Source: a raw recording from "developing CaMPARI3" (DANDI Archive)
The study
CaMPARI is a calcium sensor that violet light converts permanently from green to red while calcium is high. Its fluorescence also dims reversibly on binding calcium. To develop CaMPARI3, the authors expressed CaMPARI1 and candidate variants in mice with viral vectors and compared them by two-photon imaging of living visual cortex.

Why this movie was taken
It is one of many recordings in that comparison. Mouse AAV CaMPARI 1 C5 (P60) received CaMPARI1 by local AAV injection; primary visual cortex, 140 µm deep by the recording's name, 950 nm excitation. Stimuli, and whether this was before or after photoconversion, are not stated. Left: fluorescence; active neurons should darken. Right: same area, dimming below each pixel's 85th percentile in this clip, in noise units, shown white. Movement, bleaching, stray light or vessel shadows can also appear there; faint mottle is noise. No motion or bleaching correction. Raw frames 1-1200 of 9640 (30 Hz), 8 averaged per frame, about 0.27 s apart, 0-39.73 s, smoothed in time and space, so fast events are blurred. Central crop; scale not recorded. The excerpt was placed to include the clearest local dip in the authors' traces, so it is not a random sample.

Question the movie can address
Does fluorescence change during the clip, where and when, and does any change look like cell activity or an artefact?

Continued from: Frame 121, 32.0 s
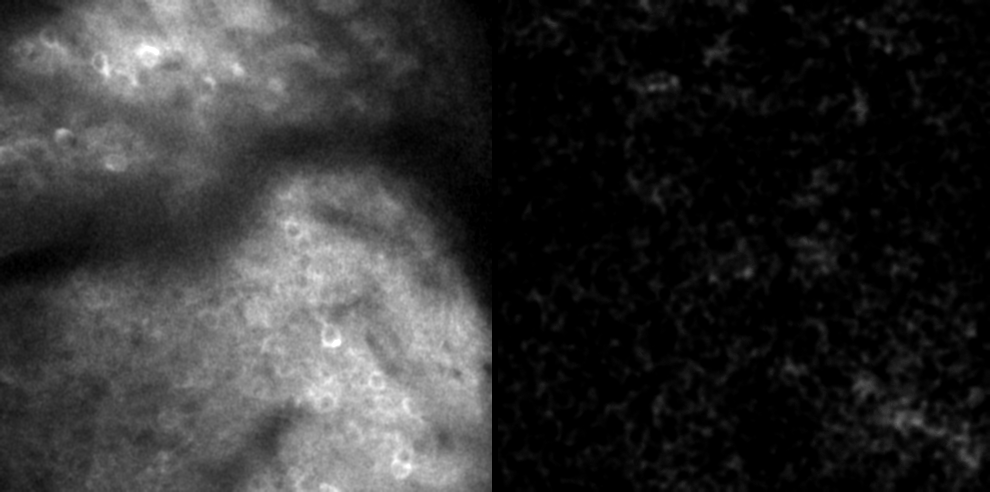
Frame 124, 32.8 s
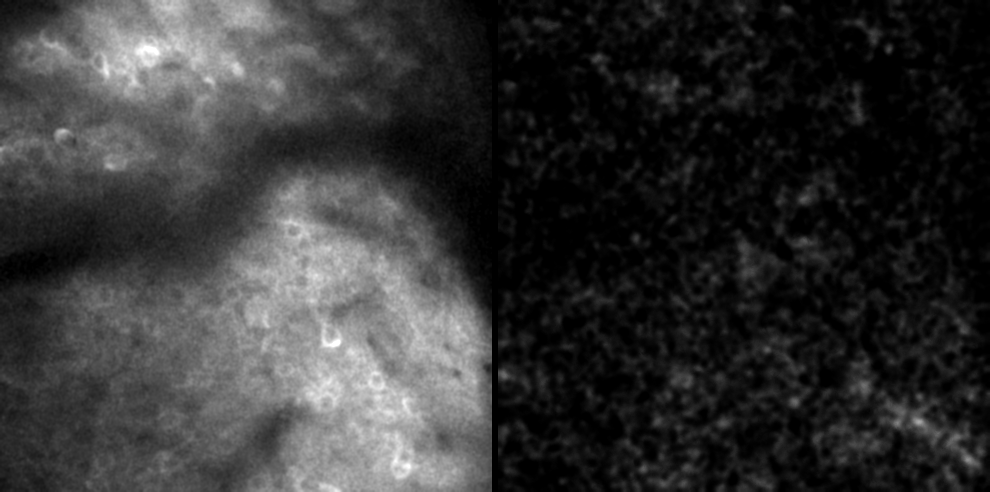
A third shared dimming begins, nearly 12 s after the second, which suggests a regularly repeated drive rather than random movement. Tissue brightness falls by about 2% between 32.0 and 32.8 s, most clearly beyond the main vessel shadow and around the smaller branch. The ring-shaped cell below the shadow starts to darken at about the same time, as it did near 8.7 and 20.4 s. Shared input could raise calcium in neuropil and in selected cells together, and vessels dilating in response would add to the broad part. In published CaMPARI1 recordings of mouse visual cortex at this wavelength, gratings lasted 4 s and were followed by 4 or 8 s of grey (PMC9871923); a 12 s cycle would fit the longer version, but this file does not state any stimulus.

The cup-shaped neuron does not dim more than its surroundings here, unlike its dip near 17 s.

The slanting band stays dim. Between the cup and the main shadow, a small spot widens into a diffuse patch that fills no soma.

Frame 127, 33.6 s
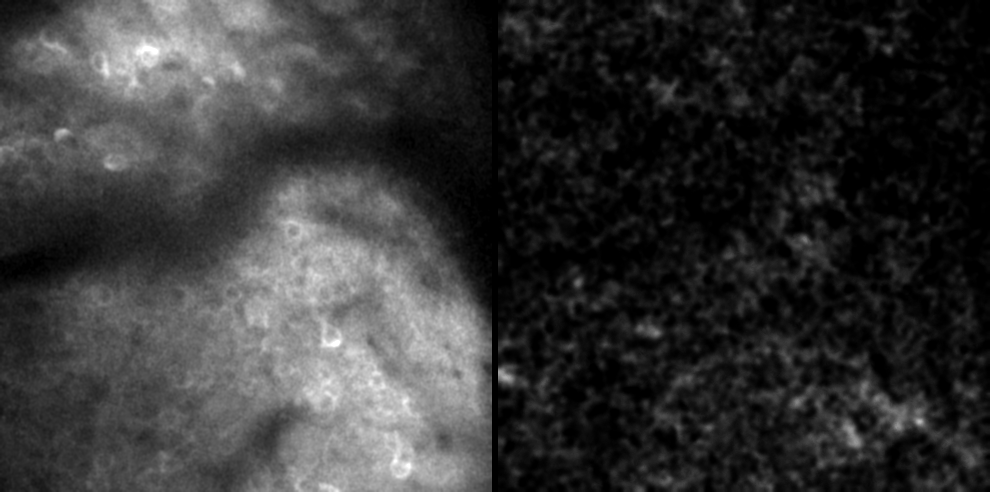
The neurons that dimmed in the two earlier episodes dim again as the shared event deepens, supporting repeated activity in the same cells. In the dimmer tissue below the shadow, the edge spot falls sharply around 33.1 s, and the ring-shaped cell of the earlier pair loses its rim again by 33.6 s. Calcium recurring in a few neurons explains a loss confined to the same soma each time, while neighbouring cells and dark gaps keep their outlines. Tissue revisiting one depth would be expected to change those too.

Weak dimming strengthens on both sides of the main vessel shadow, with tissue brightness near its low at 33.6 s. The corner patch has not clearly risen by then, so it may follow the cells with a delay; a blood-vessel response would lag neuronal calcium, but that link is a guess.

The slanting band gathers beside a ring-shaped cell while its outer end fades, and a new compact patch grows between it and the smaller branch. Both could be local calcium, but neither outlines a soma or has recovered.

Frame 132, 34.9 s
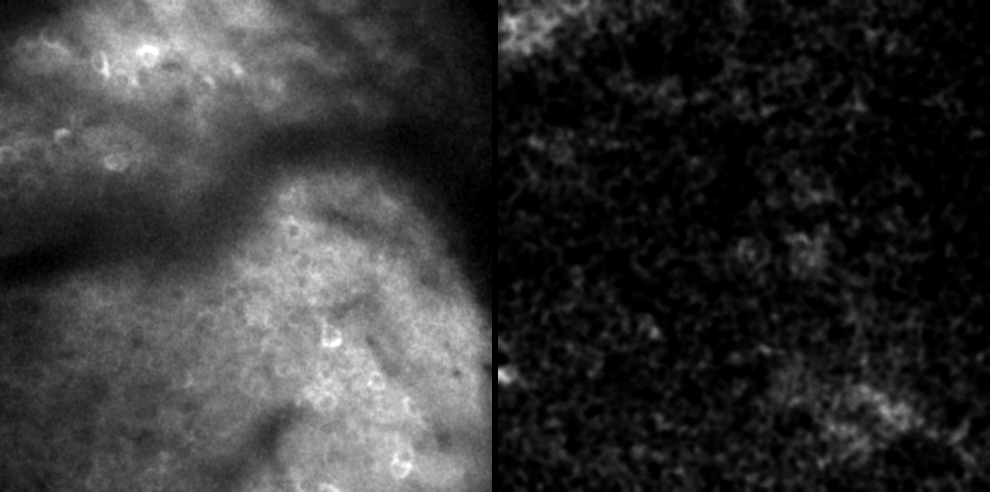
The shared dimming stays near its low, and the newest local patch fades without behaving like a single neuron. The compact patch between the slanting band and the smaller vessel branch is strongest around 33.9–34.1 s, then loosens and merges with the band into a broken loop several cells wide by 34.9 s. Calcium clearance in a small soma or dendrite could take about this long, but it would not explain the spreading outline; several processes or a changing vessel shadow are possible. Widespread weak dimming eases only slightly over the same second.

The edge spot persists, and the ring-shaped cell of the earlier pair remains sunk in the neuropil, although its spot on the dimming map shrinks. The cell-free corner patch returns from about 34.1 s, after the cells have dimmed. A vascular response to the same activity could lag in this way, though the delay was not constant in the earlier episodes. Beside the ring just beyond the shadow, a diffuse patch widens without filling the soma.

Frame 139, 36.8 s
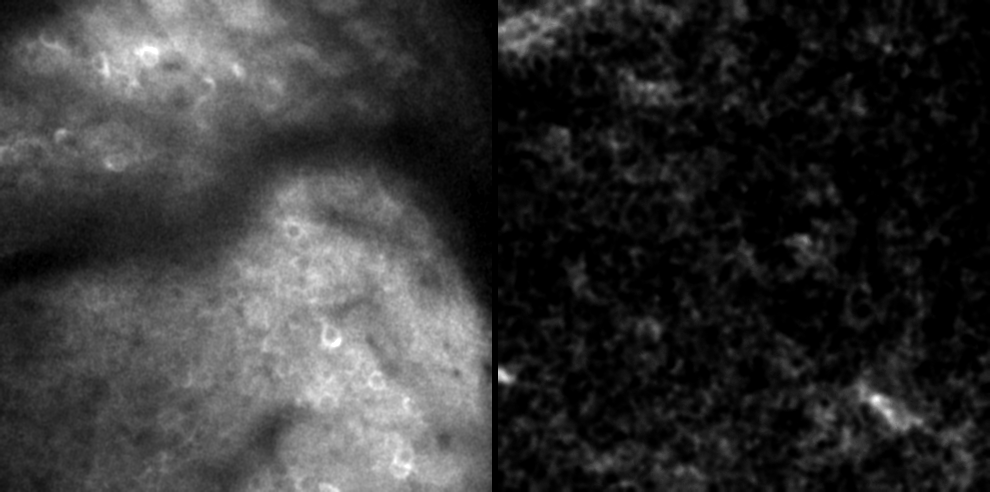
Dimming near the smaller vessel branch gathers into one slanting streak, which looks more like tissue or a vessel shadow changing locally than one neuron firing. The broken loop weakens to about 35.7 s, and its inner part keeps fading while the streak narrows and strengthens through 36.3–36.8 s, with no recovery yet. Calcium in a dendrite could dim an elongated strip, but this streak runs between and partly across neighbouring ring-shaped cells. The fine pattern of the tissue under it is also less like its earlier self than tissue elsewhere, so a small structural shift is plausible here.

Other cells keep their outlines, so this does not show the whole cortex moving. The patch beside the cell just beyond the main shadow is strongest near 35.5 s, then shrinks. From 36.3 s a faint ring of dimming appears between there and the streak. Cytoplasmic calcium around a nucleus could look like this, but it is barely above noise and no clear soma lies beneath it.

The spot on the ring-shaped cell of the earlier pair weakens by 36.8 s, while the edge spot and corner patch persist.

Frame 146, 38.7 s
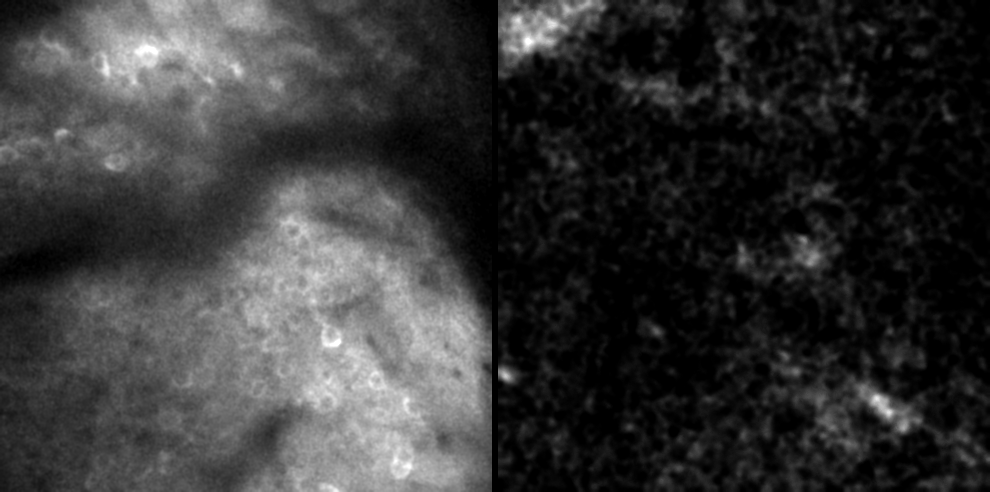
Local dimming changes differently from place to place, as expected if neurons, vessels and slow tissue shifts all contribute. The slanting streak near the smaller vessel branch is strongest around 37.1–37.3 s, then broadens slightly without recovering. Calcium lingering in dendrites could do this, but the streak still outlines no single cell.

Below the main shadow, the ring-shaped cell of the earlier pair darkens again by 37.3–37.9 s and partly recovers by 38.7 s. This repeated rise and fall in place suits calcium in that soma, although the latest change is small compared with its fall near 33 s. The edge spot weakens slightly, while the cell-free corner patch strengthens, so the corner does not simply copy the cells.

The patch beside the cell just beyond the shadow strengthens by 38.4–38.7 s without filling the soma. Cell edges there have been changing slowly throughout the clip, so gradual drift is a reasonable cause. The faint ring of dimming noted from 36.3 s disappears without becoming soma-like.

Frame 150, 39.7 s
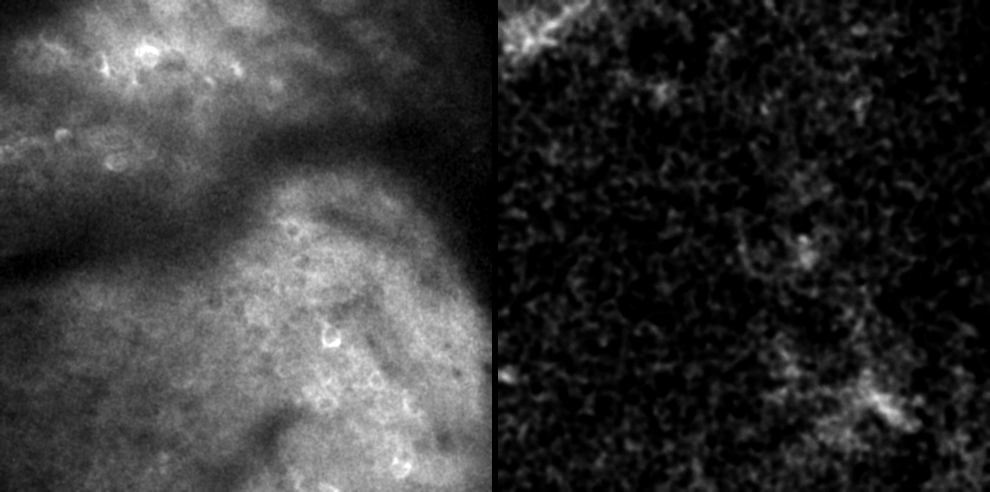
The cortex ends the clip still dim, with its candidate neurons at different stages. Below the main shadow, the ring-shaped cell of the pair has regained about half of its local loss by 39.7 s, as expected if calcium is clearing, while the edge spot stays dim. The slanting streak near the smaller vessel branch softens at its core while its inner end spreads into a wedge among several cells. It nearly recovered near 31 s and then returned more strongly, so it is partly reversible, but it fits no single neuron. The patch beside the cell just beyond the main shadow contracts to two touching spots without filling the soma. The corner patch narrows toward its border.

Across the clip, fluorescence clearly changes. Broad dimming returns about every 12 s and the ring-shaped cell below the shadow dims with it each time. The small neuron beyond the cup-shaped cell dips once near 12.8 s, and the cup-shaped neuron dips alone near 17 s. These three are the best candidates for activity. The field-wide and corner dimming may be largely vascular.

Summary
CaMPARI1 in these visual cortex neurons dims when calcium binds its calmodulin domain and should brighten as pumps and exchangers clear the calcium. Neurons appear mainly as bright cytoplasmic rings around darker nuclei, set in hazy neuropil.

Over 39.7 s, the tissue dimmed by a few percent and recovered, with main falls beginning near 8.7, 20.4 and 32 s, about 12 s apart, and bright periods near 4, 16 and 31 s. A ring-shaped cell below the main vessel shadow dimmed in all three episodes, losing its rim into the neuropil and regaining it between them. A spot at the field's edge behaved similarly. A small neuron beyond the cup-shaped cell dimmed once, deepest near 12.8 s, and the cup-shaped neuron dipped about 6% alone from 16.0 to 18.7 s. Cells did not move sideways, and most outlines stayed the same within noise. Slow structural change was clear mainly at the cell edges just beyond the shadow and, late, under the slanting streak. Successive bright periods were about 1% lower each time, so slight bleaching or drift is possible.

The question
Yes, fluorescence changes, and some changes look like cell activity. The soma-sized dips stay in place, spare the tissue around them and recover. Strong local changes in the 10–13.5 s episode were nearly all dimming, whereas a depth shift should brighten some places too. The three neurons above are therefore probable calcium responses, though no independent calcium measurement proves it. The cup-shaped neuron's open rim was an effect of dimming beside a saturated lower rim, not evidence of movement. The field-wide dimming and the cell-free corner patch are probably at least partly vascular: gratings alone dim calcium-insensitive GFP in mouse visual cortex (PMC12119086). Five other CaMPARI1 recordings from this comparison, from several mice, also dim about every 12 s, at nearly the same point in the frame count. That suggests a timed stimulus, and published work used 4 s gratings with 4 or 8 s of grey (PMC9871923). This file does not state one, so the link to vision is inferred.

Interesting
1. Broad dimming keeps a 12 s schedule shared with other mice, which free-running vessel oscillations would not do. I am fairly confident that it follows the recording schedule, but unsure how much is neuropil calcium and how much is blood. Imaging a calcium-insensitive fluorophore and labelled plasma with the stimulus log would separate them.

2. The ring-shaped cell below the shadow dims in every episode, the small neuron in only one, and the cup-shaped neuron between episodes. These could be a broadly responsive cell, a selective cell and spontaneous firing. Confidence is low with three cycles. Sorting the full recording by stimulus direction would test it.

3. Some cells show clear dark nuclei while others look filled or blurred. Most differences are probably focal, but a few cells could have sensor in the nucleus, sometimes a sign of overexpression with related indicators. Confidence is low. Depth stacks with a nuclear stain, compared across expression times, would tell.

